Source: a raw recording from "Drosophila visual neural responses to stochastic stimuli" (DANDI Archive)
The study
The authors change ion channel expression in single cell types of the fly's motion-detection circuit and ask how the timing of excitatory and inhibitory inputs relates to the speed tuning of motion detection. T4 cells, which respond to moving light edges, receive excitation from Mi1 and Tm3 and inhibition from Mi4 and CT1.

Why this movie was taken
It is one of many recordings collected to measure the activity of individual cell types during visual stimulation, in manipulated and control flies. Here a living female Drosophila melanogaster carries RNAi against the potassium channel slowpoke in Tm3. Two-photon imaging (930 nm) of the optic lobe shows Tm3 axons with GCaMP6f, brighter when calcium rises. There is one fluorescence panel. The clip is an arbitrary excerpt (raw frames 4345-5124 of 11577), 4 raw frames averaged per movie frame, about 0.31 s apart, 0 to 59.69 s, assuming 13 Hz (the series header says 3 Hz, taken to be an error). Averaging hides faster changes. Stimulus content and times are not stored; stripes or uniform flicker are probably stray stimulus light. Frames appear already motion-corrected, so black margins and jumps may occur. Smoothing is 1 px, contrast is fixed, and bleaching is uncorrected. Scale and orientation are not recorded.

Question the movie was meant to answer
Does calcium in Tm3 axons with slowpoke RNAi change during the visual-stimulus session, and if so where and with what time course?

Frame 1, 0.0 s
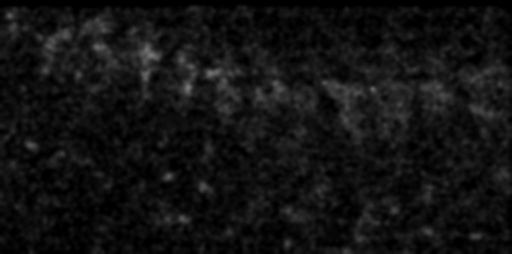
Tm3 neurons are columnar cells of the fly's ON pathway, each sampling a small patch of visual space. In earlier work, photoreceptors drive the lamina cell L1, whose glutamate inhibits its medulla targets, with GABA also contributing to ON selectivity (PMC6845231); brightening silences L1, so Tm3 is released from inhibition and depolarises. Calcium then enters its axon terminals and triggers acetylcholine release onto T4 dendrites in medulla layer 10, alongside Mi1 excitation and Mi4 and CT1 inhibition. T4 computes direction from the relative timing of these inputs. Slowpoke is a BK-type potassium channel, opened by depolarisation and calcium, that helps repolarise the membrane. Knocking it down in Tm3 could prolong or reshape the calcium signal, and so shift T4's speed tuning; this clip alone has no control for comparison.

At this moment the axons look weakly active. GCaMP6f is dim, outlining a band of regularly spaced patches, probably about one Tm3 terminal per medulla column, with a few small puncta in a sparser, deeper layer, perhaps a second arbor level of the same cells. The terminals toward one end of the band (end A) are brighter than those toward the other (end B), but one frame cannot separate higher calcium from more indicator or better focus. This serves as the reference level for later changes, not a proven resting state.

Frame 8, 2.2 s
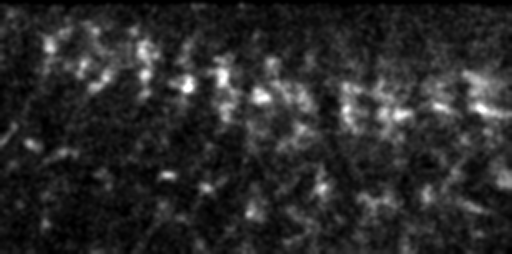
Calcium is now rising in Tm3 axons across the whole row of columns. The terminals stayed near their reference level until 1.5 s, then GCaMP6f brightened steeply over the next two frames. At 1.8 s the increase was strongest in terminals toward the end of the band that had been dimmer, and by 2.2 s the opposite end had joined. Deeper puncta and thin processes brightened too, so the response is not confined to the main terminal layer.

Such widespread recruitment fits a shared visual drive: a brightening that silences L1, depolarises Tm3 and opens voltage-gated calcium channels. The lag could reflect an edge crossing neighbouring columns' receptive fields, or simply uneven drive. Stray light alone would not favour the terminals so strongly over the surrounding tissue, though a focus shift may contribute. With less slowpoke, repolarisation would probably be weaker, but only the decay, compared with controls, could show that.

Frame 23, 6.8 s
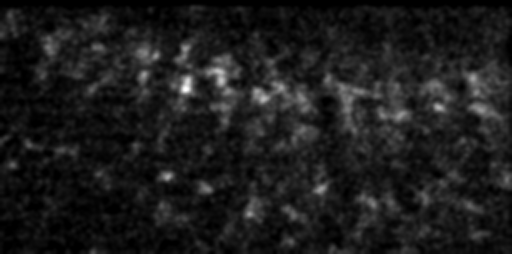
Tm3 calcium rises and falls within one longer response instead of settling after the first peak. GCaMP6f dropped by up to about half across end A and mid-band within a second of the first rise, far less at end B, then climbed to a second peak of similar overall strength at 4.0 to 4.9 s. The columns are not in lockstep: mid-band terminals and their end A neighbours recovered first at 3.7 s and sagged by 5.2 s while end B stayed bright. By 6.8 s end A is back near reference and end B has lost over half its 6.2 s signal, yet one column on the end A side of mid-band rebrightens to about twice its 6.2 s response.

This staggering favours local visual drive, perhaps light and dark features passing over neighbouring receptive fields. When light falls, L1 would again inhibit Tm3, calcium channels would close, and pumps and exchangers would clear calcium. Partial clearance within about a second shows the knockdown does not lock terminals in a high-calcium state, presumably because other potassium channels still repolarise them; a subtler slowing remains possible. The tissue jerked and blurred briefly at 5.8 s, so that frame is unreliable, but it was back in place by 6.2 s.

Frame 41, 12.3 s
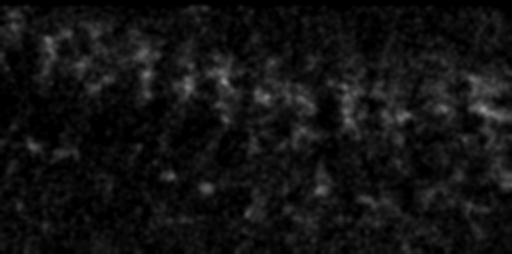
Tm3 axons have gone quiet and then show a small early stir at the two ends of the row. Calcium falls along the whole row within about a second of 6.8 s and stays low to 11.4 s. The mid-band terminals that had rebrightened lose most of their GCaMP6f signal by 7.7 s, and deeper puncta fade with them. One hooked mid-band terminal keeps much the same outline at 10.5 and 11.4 s but is far dimmer than at 6.8 s, so lost focus alone is an unlikely cause, and bleaching would not be this abrupt.

Probably the visual drive paused or turned dark or steady, letting L1's glutamate hold Tm3 below the range where calcium channels open. Tm3 with less slowpoke can therefore stay quiet, without obvious runaway activity, though undershoot or adaptation could also contribute. At 11.7 to 12.0 s the outermost terminals at both ends brighten by half to more than their own resting level, while mid-band rises less. The end A terminals have largely settled by 12.3 s, but end B stays partly raised. Because the terminals brighten in place, this is probably a weak response in the outermost columns, as if drive first reached the edges of the imaged visual field.

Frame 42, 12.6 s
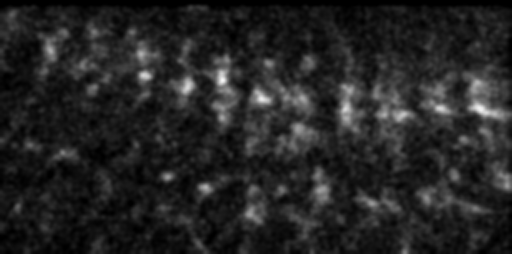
Tm3 axons leave their quiet period along the whole row, with calcium rising within one 0.3 s frame, most strongly from mid-band to end B. There GCaMP6f reaches roughly two and a half to three times its resting level while terminals stay in nearly the same places. Fainter arbor between the main terminal layer and the deeper puncta brightens too, and puncta below mid-band rise about as steeply as the terminals above them. Columns between end A and mid-band roughly double, and only the outermost end A terminals rise modestly, so the response is graded along the row rather than confined to one half.

A widespread brightening, strongest over part of the visual field, would explain this: L1 releases less glutamate, Tm3 depolarises and calcium channels reopen. The fast return suggests that the quiet terminals remained excitable despite reduced slowpoke, and that they were waiting for drive rather than exhausted.

Outlines sharpen and thin deeper processes appear, so a slight refocusing may add to the rise. It would not easily make terminals and the surrounding arbor brighten together by this much.

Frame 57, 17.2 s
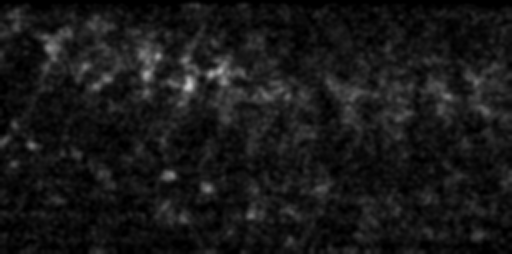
Tm3 axons stay active for about four seconds and then shut off in sequence along the row. The outermost end A terminals, weakest at 12.6 s, have fully joined by 12.9 s, so that gradient was staggered recruitment more than a lasting difference between columns. Calcium then fluctuates: most terminals dim at 14.2 s, recover by 14.5 s, sag again near 16.0 s and rebrighten at 16.6 s.

At 16.9 s end B loses about three quarters of its GCaMP6f response in one 0.3 s frame, while a few neighbouring columns between end A and mid-band hold theirs; by 17.2 s they too have fallen by more than half. Drive that stops over one part of the visual field before another would explain this, as L1 inhibition returns column by column. It could also reflect columns with slower clearance.

Thin processes that hardly respond remain visible, and even stand out more, as the responsive cores dim, so the tissue has not left the imaging plane and the fall is probably real calcium clearance. Low-slowpoke terminals can thus come down from a strong response in well under a second, although whether controls are faster cannot be read from this clip.

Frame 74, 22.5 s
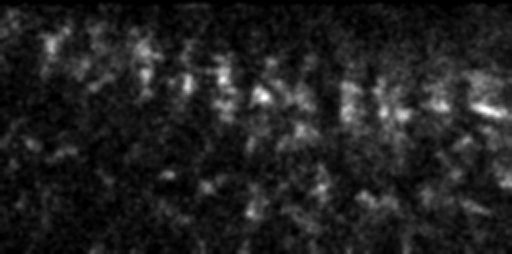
Tm3 axons pass through a second quiet period and then fire up again, starting at the two ends of the row. The terminals still bright at 17.2 s lose most of their GCaMP6f signal by 18.2 s, and the row stays low through 20.6 s. At 21.5 s the outermost end A terminals have brightened, and by 21.8 s they and end B have about doubled while mid-band has barely risen. By 22.5 s calcium has climbed steeply from mid-band to end B, with deeper processes there lighting up too, while end A gains little more.

The outer columns stirred first before the previous bout as well, near 11.7 s. Drive that reaches the edges of the imaged visual field before its centre would explain this, with columns leaving L1 inhibition at different moments; a difference in threshold between columns could also contribute. The terminals brighten in place, so refocusing is unlikely to account for the sequence. Repeated quiet and recovery again suggest that low-slowpoke terminals repolarise and stay excitable.

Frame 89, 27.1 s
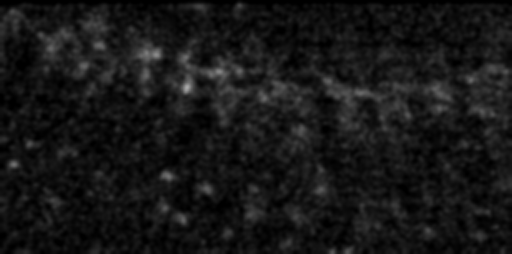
Tm3 calcium dips, climbs to the highest level of this bout and then drains along the row in under a second. GCaMP6f sags in nearly all terminals by 24.0 s, then rises across the row to a peak at 24.9 to 25.2 s, when end B terminals reach about four times their resting level. It drops by about a third to a half in a single frame at 25.5 s and recovers by 25.8 to 26.2 s. Because columns move together, a shared, rapidly varying drive that repeatedly relieves and restores L1 inhibition is plausible.

From 26.2 to 27.1 s the row empties. Mid-band falls first, two end B terminals linger until about 26.8 s, and one column between end A and mid-band is the last of the main row to fade, with a deeper punctum below its neighbour lingering too. At 27.1 s a thin process stands out along the row, but similar thin, weakly responsive structures were present all along and show once the bright terminals dim, so this is probably real calcium clearance rather than a plane shift. A fall this quick gives no sign of grossly weakened repolarisation, though only controls can reveal a subtler effect.

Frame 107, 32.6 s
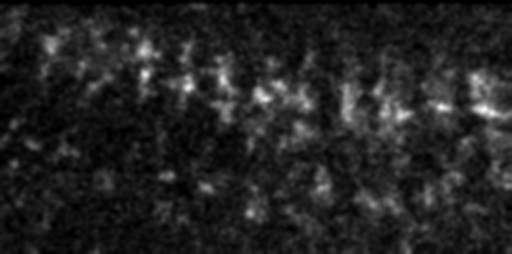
Tm3 axons spend a third quiet spell, about four and a half seconds long, and then calcium surges along the entire row. GCaMP6f stays near the same low level as in the earlier rests from 27.4 to 31.7 s, and the deeper puncta fade as well. At 32.0 s, within one 0.3 s frame, every column brightens: end B triples, mid-band doubles and end A almost doubles. After a slight sag the row climbs further by 32.6 s, and deeper arbor near end B lights up too.

Unlike the previous two bouts, no end clearly precedes the middle here. A widespread brightening that relieves many Tm3 cells of L1 inhibition together fits best. The faint structures visible at rest stay in view across the rise, so refocusing is unlikely to explain it. Low-slowpoke terminals again rest for seconds yet respond strongly, arguing against sustained hyperactivity but not against altered kinetics.

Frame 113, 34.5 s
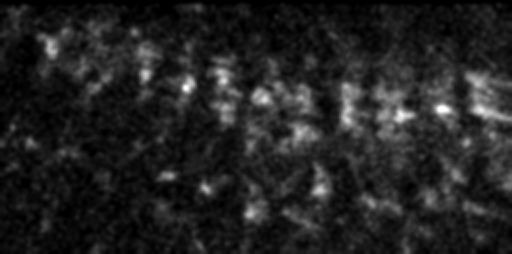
Tm3 axons hold their calcium high for about two seconds after the surge, instead of dropping back within one as much of the row did after the first rise. Every terminal stays bright and keeps its outline. GCaMP6f climbs by nearly a third to 33.8 s, most clearly at end A, in the columns next to mid-band and in the compact cores of end B. By 34.5 s nearly the whole row has eased, with end A losing most.

Because the terminals stay in place, calcium entry is probably continuing to balance pumping. In earlier work Tm3 responded only transiently to a steady light step (PMC6845231), so continued or repeated brightening that keeps relieving L1 inhibition is more likely than constant light, with frame averaging merging brief responses. Reduced slowpoke could also prolong depolarisation, but earlier falls within a second make it an insufficient explanation alone. The decline may mark the start of clearance or only a dip within the response.

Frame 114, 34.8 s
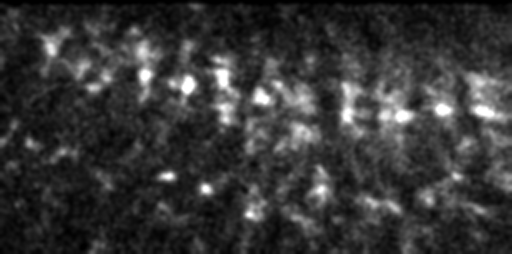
Tm3 axons take in a fresh load of calcium on top of the sustained response, so the easing at 34.5 s was a brief dip and not the start of lasting clearance. Within one 0.3 s frame, GCaMP6f brightens along the whole row to the strongest level yet. The gain is largest in the columns between end A and mid-band, where compact cores intensify in place and their thin stalks and side lobes become visible. Mid-band and end B gain nearly as much, and two deeper puncta brighten too. End B cores already sit near the top of the displayed range, so their gain is probably understated.

A new brightening over much of the visual field, relieving L1 inhibition again, would reopen calcium channels while calcium is still elevated. Weaker slowpoke braking might enlarge such a summed response, but only controls could show it. Dim tissue between terminals also brightens, so some stray light or out-of-focus GCaMP6f adds to the rise, but far less than the terminals gain.

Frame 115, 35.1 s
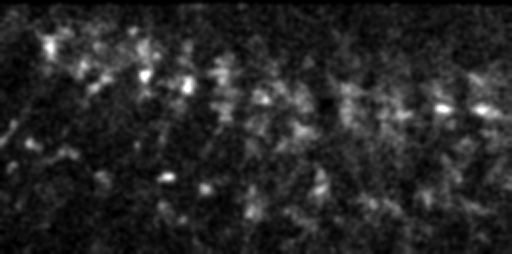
Tm3 axons lose most of that brief extra calcium within one 0.3 s frame, and most of the row returns to about its 34.5 s level. The drop is steepest from mid-band toward end B, where GCaMP6f falls by more than a third and ends slightly below that level. The two end B cores ease by about a quarter but remain bright. End A and its neighbours keep part of the gain, and the outermost end A terminal even brightens slightly, so this is not a uniform drop in indicator signal.

A brief, strong drive that ends sooner over the central columns could explain the split: L1 inhibition returns there first, channels close and calcium is pumped out. Most terminals stay in place with the same overall pattern, so a real calcium fall is the simpler reading. One core turns more ragged and thin oblique processes appear below end A, so a slight local focus change may exaggerate it. One frame pair is too coarse to judge slowpoke's role in repolarisation.

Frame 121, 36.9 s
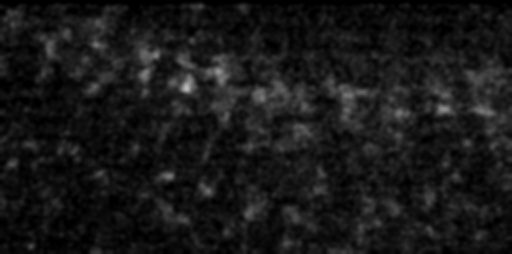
Tm3 axons are ending their sustained response, and columns let go of their calcium at different times. Mid-band falls by 35.7 s and then holds at a lower plateau for about a second. End A, still bright at 35.7 s, fades to near rest by 36.6 s, and deeper puncta dim partly. The two compact cores of end B stay high through 36.6 s, then lose about two thirds of their remaining GCaMP6f response in the next 0.3 s frame. At 36.9 s one column between end A and mid-band is among the slowest to fade.

Terminals dim in place, and the faint structures seen at rest remain visible through the last drop, so this is probably real clearance: returning L1 inhibition, or a fading drive, closes calcium channels and lets pumps catch up. Columns losing drive at different times could explain the stagger, since the same cells can fall quickly once they start. Low-slowpoke terminals can still come down from a long response, but whether they do so more slowly than controls remains unknown.

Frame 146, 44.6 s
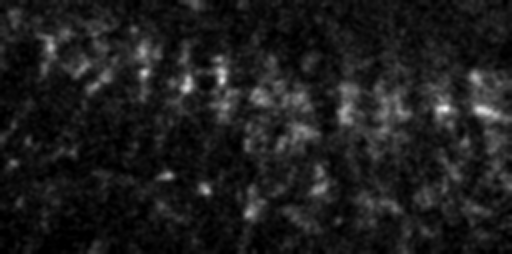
Tm3 axons finish clearing calcium, rest for a fourth quiet spell, then reload from the ends of the row toward its middle, end A first. GCaMP6f is near its resting level across the row by 37.8 s and stays low through 41.2 s. At 41.5 s the outer end A terminals more than double within one frame while the rest of the row rises by about half its resting level or a little more. By 41.8 s the outermost end B terminal has joined, and by 42.2 s end A has already lost more than half of its response.

End B climbs on to 43.4 s, while mid-band and the columns next to it catch up only by about 44 s, over two seconds after end A. Drive that moves inward from the edges of the imaged visual field, releasing columns from L1 inhibition at different times, would explain this slow build-up. The tissue jitters sideways between about 43 and 44.3 s, so single-frame changes there are less certain, but the ends-first order was set earlier. Low-slowpoke terminals remain excitable after long activity, but their kinetics still need controls.

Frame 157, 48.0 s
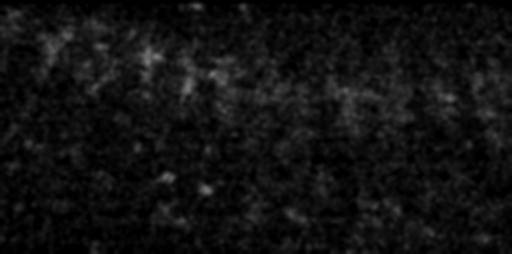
Tm3 axons hold raised calcium for about 1.6 s, then three neighbouring columns between end A and mid-band surge before the whole row clears. The rise begins at 46.5 s and peaks at 46.8 s: their compact GCaMP6f cores brighten sharply in place and two deeper puncta brighten with them, while end B cores gain little and the outermost end A terminal does not share the surge. Local brightening that relieves these columns of L1 inhibition on top of ongoing drive would fit. These columns may also respond more strongly or carry more indicator. The puncta, which also brightened at 34.8 s, are probably deeper parts of the same axons.

By 47.1 s, one frame after the peak, end B and its neighbours have lost most of their signal, while two surged columns stay bright through 47.4 s and reach rest by 48.0 s, more than half a second later. Their higher peak may explain part of the lag, but columns here also cleared last near 17 and 27 s, so later-ending drive or slower clearance is possible. One punctum fades on the same late schedule, and both stay in place, favouring real clearance. Low-slowpoke terminals again clear substantially within about a second; subtler slowing remains untested.

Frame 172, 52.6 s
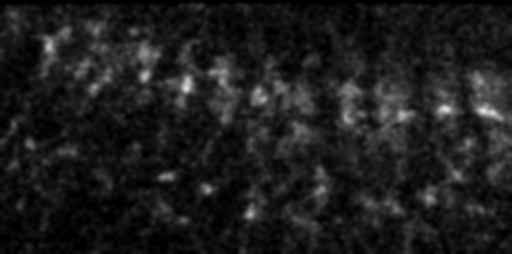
Tm3 axons rest through a fifth quiet spell and then reload with calcium, again starting at the outer columns. GCaMP6f stays low to 51.4 s, and the deeper puncta dim too. At 51.7 s the outermost terminals at both ends roughly double, end A slightly ahead, while mid-band rises by about half. At 52.0 s the row dips, most of it close to rest, before end B, mid-band and the deeper arbor there climb through 52.3 and 52.6 s while end A eases. Columns leaving L1 inhibition at different times would give this order.

Activity has now restarted near 2, 12, 22, 32, 42 and 52 s and ended near 7, 17, 27, 37 and 47 s: about five seconds raised and five low. Control Tm3 axons in other flies of the same dataset alternate on a similar ten-second cycle, so the rhythm is probably externally timed visual stimulation and not a product of the knockdown. The clock-like falls also make returning L1 inhibition and calcium clearance their likely cause.

Terminals brighten where they were faintly visible at rest, so refocusing is unlikely to drive the rise. Low-slowpoke terminals follow this cycle repeatedly; whether their kinetics are altered needs matched controls.

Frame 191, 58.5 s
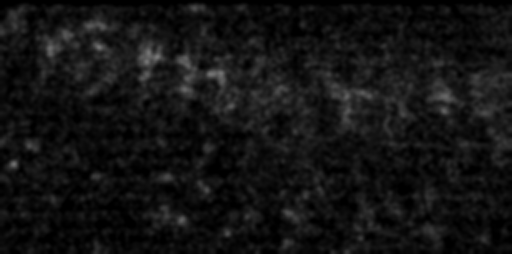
Tm3 axons complete a sixth active bout, holding raised calcium for about five seconds before clearing into another rest, as the ten-second cycle predicted. After a dip at 52.9 s, most of the row reaches a high level at 54.2 to 54.8 s, with end A peaking last at 54.8 s. The whole row sags at 55.1 s, including the end B cores, and rebounds by 55.7 s, when those cores reach their own maximum while mid-band only regains its earlier level. The columns between end A and mid-band and their deeper puncta dip and recover together in place, supporting real calcium changes and local differences in L1-gated drive.

At 56.9 s most of the row has lost half or more of its GCaMP6f response, and by 57.2 s nearly all terminals are close to rest. One column between end A and mid-band and a few deeper puncta fade last, as columns in that part of the row did at the ends of earlier bouts. The thin processes that become visible toward end B were largely outshone during the bout, so they do not require movement; a faint drop between terminals allows some stray light. Low-slowpoke Tm3 axons thus respond and recover repeatedly; whether their kinetics are altered needs controls.

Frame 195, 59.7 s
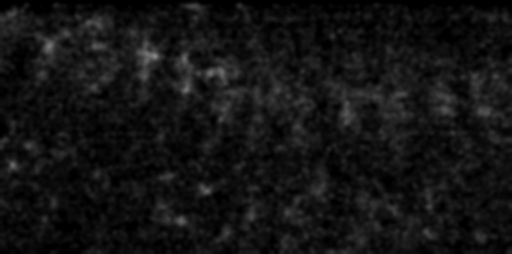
Tm3 axons stay at rest, with calcium low along the whole row and no sustained rise to 59.7 s. Terminals toward end A and a few deeper puncta remain faintly in place, so the same tissue is still in view and simply quiet. Toward end B, the thin branched process seen at 58.5 s gives way to a small, dim core. Its signal is no larger than the frame-to-frame flicker, so this is not a new response. Resting brightness is close to that of the first rest, so neither bleaching nor a build-up of calcium is apparent across the clip.

Probably L1's glutamate, or the absence of changing light, is keeping Tm3's calcium channels mostly closed while pumps hold calcium down. The ten-second cycle would put the next bout near 62 s, after the clip ends, so this silence fits the pattern without testing it. Across the clip, low-slowpoke Tm3 axons load and clear calcium in six bouts, with columns differing in when they start and stop. Whether slowpoke loss alters their kinetics needs stimulus times and control flies.

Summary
Tm3 neurons carry brightening signals to T4 cells. In earlier work, light silences L1, whose glutamate inhibits Tm3; Tm3 then depolarises, calcium enters its terminals and acetylcholine is released. Slowpoke normally helps repolarise the membrane. In this movie, Tm3 axons with slowpoke knockdown loaded and cleared calcium in six bouts, starting near 2, 12, 22, 32, 42 and 52 s and ending near 7, 17, 27, 37, 47 and 57 s. Within bouts, calcium sagged and recovered, and columns were staggered. The outermost columns rose before mid-band in four bouts (11.7, 21.5, 41.5 and 51.7 s), end B (the dimmer end at rest) led slightly in the first, and the whole row rose together at 32.0 s. At the end of every bout, one column on the end A side of mid-band was the last, or tied for last, of the main row to clear, 0.2 to 0.8 s after end B. The regular cycle suggests external visual timing, while the stagger suggests drive varying across the visual field. Most terminals fell to near rest within about a second. Weakly responsive structures kept nearly the same brightness at rest and in activity, so movement explains little of the cycle; a jerk at 5.8 s and sideways jitter near 43 to 44 s affect only those moments.

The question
Yes, calcium in Tm3 axons changes, repeatedly and along the whole row. The main terminals change most, with deeper puncta following. The time course is about five seconds raised and five low. Typical active terminals reach two to three times their resting brightness, and end B reaches about four times at its peaks. Resting levels do not drift, so bleaching is negligible. The brightest cores are clipped at their peaks, so those amplitudes are lower limits.

The movie answers the question only partly. Without stimulus times, it cannot link a rise to a stimulus. Two control flies from the same dataset show a similar ten-second cycle and also fall mostly within about a second, so neither the rhythm nor a gross slowing can be attributed to the knockdown. Relative responses were larger in the three knockdown flies examined than in these two controls, but focus, brightness and possibly the stimulus differ, so this is no test of slowpoke.

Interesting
First, resting and active frames show different terminal shapes, although the tissue stays in register. Some thin processes hardly change while compact cores next to them triple. Either calcium rises in particular subregions of each axon, or some labelled processes belong to weakly responding cells. I am confident of the difference, not its cause. A calcium-insensitive red marker imaged alongside GCaMP6f, with sparse labelling, would separate these.

Second, the outer columns tended to start first, and columns just on the end A side of mid-band stopped last; three of them also surged together at 46.8 s. They could see different parts of the stimulus, differ in threshold or clearance, or carry more indicator. My confidence in the timing is moderate, because the lags are only one to a few frames. Mapping receptive fields and presenting full-field flashes would test this.

Third, the puncta form a second layer parallel to the terminals, and they usually rose and fell with nearby terminals, suggesting that calcium signals reach two levels of the same axons. I am fairly sure of the coupling, but not that they share cells. Sparse labelling with volumetric imaging could trace them and compare their kinetics in knockdown and control flies.

